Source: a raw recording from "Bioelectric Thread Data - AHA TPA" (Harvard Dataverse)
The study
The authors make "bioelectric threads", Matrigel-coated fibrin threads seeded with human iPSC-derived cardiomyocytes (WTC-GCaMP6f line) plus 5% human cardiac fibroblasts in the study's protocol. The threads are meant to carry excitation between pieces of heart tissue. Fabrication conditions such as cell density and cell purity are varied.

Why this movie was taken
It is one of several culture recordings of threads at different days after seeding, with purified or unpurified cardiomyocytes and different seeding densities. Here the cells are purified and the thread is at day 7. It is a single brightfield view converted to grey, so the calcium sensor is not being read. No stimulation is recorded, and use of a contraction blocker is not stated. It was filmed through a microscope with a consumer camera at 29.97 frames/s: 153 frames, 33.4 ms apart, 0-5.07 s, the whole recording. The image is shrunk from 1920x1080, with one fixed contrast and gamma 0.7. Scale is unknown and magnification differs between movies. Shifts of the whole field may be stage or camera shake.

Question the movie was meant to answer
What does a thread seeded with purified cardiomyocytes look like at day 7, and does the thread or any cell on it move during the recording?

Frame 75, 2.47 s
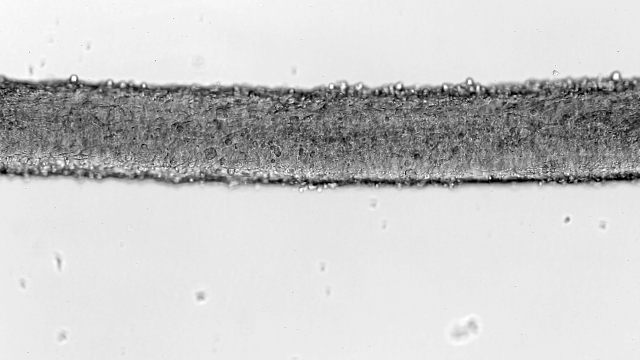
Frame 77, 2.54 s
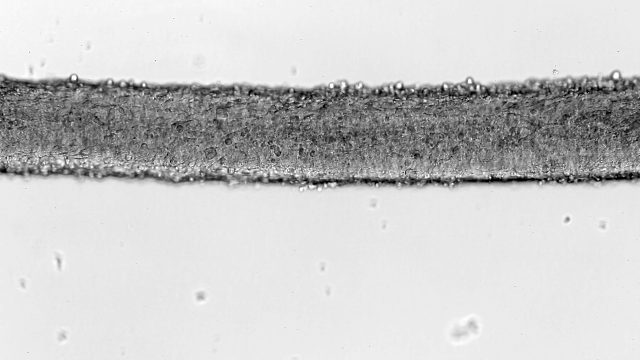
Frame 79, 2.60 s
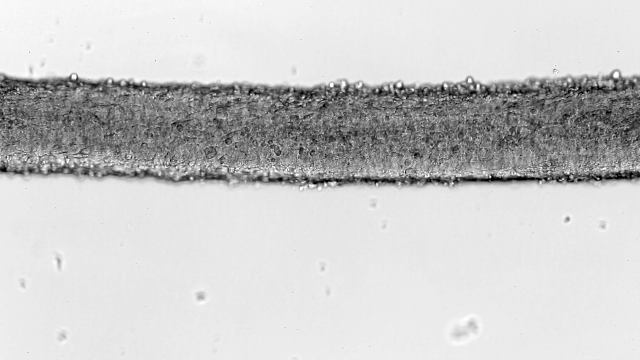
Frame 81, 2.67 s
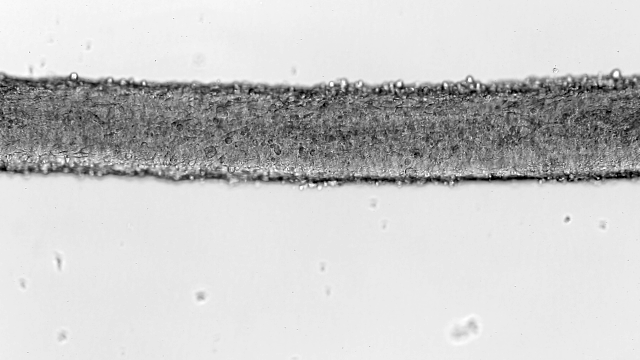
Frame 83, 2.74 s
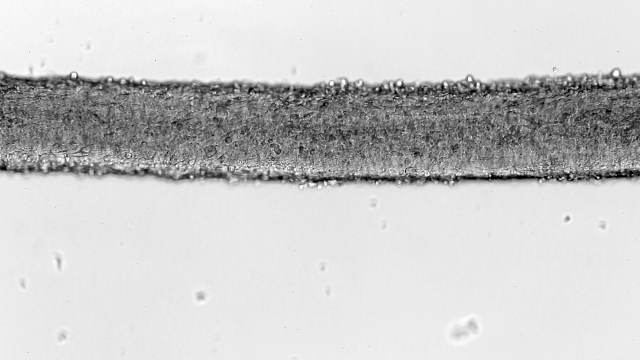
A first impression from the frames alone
The thread goes out and back by different paths: core outlines lose focus before the main swing and return before it ends. Frames: the curved dark outlines in the core are already fading at 2.43-2.54 s, when sideways displacement is close to zero. They stay weak through the turning point at about 3.2-3.3 s, where speed is near zero, so this is not motion blur. They are recognisable again at 3.44-3.50 s, while the thread is still about 2-4% of its width from rest. Some outlines in the lower cell band look clearer during the swing. So at similar sideways positions the image differs on the way out and on the way back. Inference: the thread also rolls or moves in depth, and this component leads the sideways one. That would suit torsion or out-of-plane bending from cells spread unevenly around the strand. The notes mention roll or depth change but not this phase difference, which could also explain why the in-plane motion looks two-phase.

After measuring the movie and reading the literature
Heart-cell thread appears to roll before it swings
In the one movement filmed of one thread coated with heart cells, the thread appears to roll slightly about its long axis about 0.2 s ahead of its sideways swing and to unroll before the swing ends, so it looks different going out and coming back at the same sideways position.

What cannot be tested comes first: there is one movement of one thread, one focal plane and no side view, so rotation is inferred.

A fibrin thread coated with purified human heart cells, day 7, moves once in 5 s. The first reader noticed that dark outlines in it fade before the main sideways swing and return before it ends. That is real. Dish debris stays within 0.04 px while the margins go 1.2 px one way, then 7 px the other. After subpixel alignment, the core's likeness to rest is 0.80 going out and 0.97 coming back at about -2 px. The word "focus" is wrong: fine detail in the core stays within about 5% of rest. The pattern changes.

Interior features lag the margins, by up to 2.7 px in the middle and less than 1 px near the edges. This lag reaches half height 0.17 s and peaks 0.23 s before the swing, and falls 0.10 s earlier, at 6 of 6 positions. Pairing each return frame with an outgoing frame is decisive for the loop: paired by sideways position the core looks different (0.87-0.91 for frames 103-108); paired by lag it matches at 0.98-0.99 in 10 of 10. A rigidly moved rest image gives no lag, and blurring it gives at most 0.45 px against 2.4 px, so grey conversion, shrinking, compression and my averaging do not create it.

A roll of a few degrees fits best. At the peak a second image component lies ahead of the margins, as a far face would, and simulated sliding of one face does not give it. Against this, that component does not shrink when the lag is small, and the lag profile is not a clean circle. A whole-thread depth change or surface sliding may contribute.

The lead is not general. It appears, small, in 2 of 2 beats of the day 5 thread, where likeness does not follow the lag alone, and is absent in the single day 3 movement; two other movies cannot be tested. Uneven cell coverage as a cause is untested, and so is contraction itself here.

The record does not mention thread motion and no source paper was found. The nearest paper, on contracting fibrin microthreads, tracked strain and in-plane angle, with no match for roll; twisting engineered tissue and depth-dependent contraction are already in print. What is left is modest: margin and core of such threads should be tracked separately, because sideways tracking alone mixes two motions.

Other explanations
A. Whole-thread depth change as main cause: about 12%. For: edge gradients change (top +5%, bottom about -10%); depth is not measurable; heavy blur can bias the edge threshold by up to 0.45 px. Against: core detail is largely kept, a simulated blur gives at most 0.45 px of offset against the measured 2.4, and a uniform depth shift does not predict a lag graded across the width. Some depth change alongside is likely.

B. Surface layer sliding over the fibrin core, no roll: about 10%. For: gives the same near-face lag; the second component does not scale as a rigid roll should. Against: a component ahead of the edges, not reproduced by simulated sliding.

C. Camera shake, blur or compression: about 2%. Debris still; likeness lowest as the thread slows; rigid-shift null zero.

D. Flow or handling instead of a beat: not excluded from one event in 5 s. Against, by analogy only: day 5 repeats similar movements in 2 of 2 beats.

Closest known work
Nearest: PMC6004416 (opened, passages): human stem-cell cardiomyocytes on fibrin microthreads, contracting from day 7, filmed and speckle-tracked for strain, rate and in-plane angle. Same construct type; a find for rotation, twist, torsion, bending, focus and out-of-plane had no match. Left as new: only the lag-before-swing loop.

PMC10643565 (opened, passages): 3D brightfield of cardiomyocyte clusters; contraction differs by plane and angle, and 2D video can mislead. Clusters, no such loop in passages read.

PMC11653608 (opened, passages): layered printed cardiac tissues that twist by design; no such loop in passages read.

PMC13492994 (opened, passages): displacement modes of microbundles, with lateral and minor twisting modes.

PMC7511828 (opened, find only): hiPSC-cardiomyocyte monolayer motion vectors; no match for loop, trajectory or hysteresis.

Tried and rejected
Integer-shift correlation dropped: a 0.4-px rigid shift alone lowers it to about 0.83. First lower-band window lay partly on background. A purely circular roll profile fits only roughly. Axial strain: none above 0.02%. Travelling offset along the thread: none, peaks at frames 91-93 everywhere. The null at -6.9 px in a check returned a false 1.9 px offset, because a single-frame search starts at zero and is limited to 4 px; repeated with the frame-by-frame search used for the movie it is 0.00. Day 3 background strip hit the tracker limit, so camera shift is not excluded there. A check failed in part; a check gave no output.

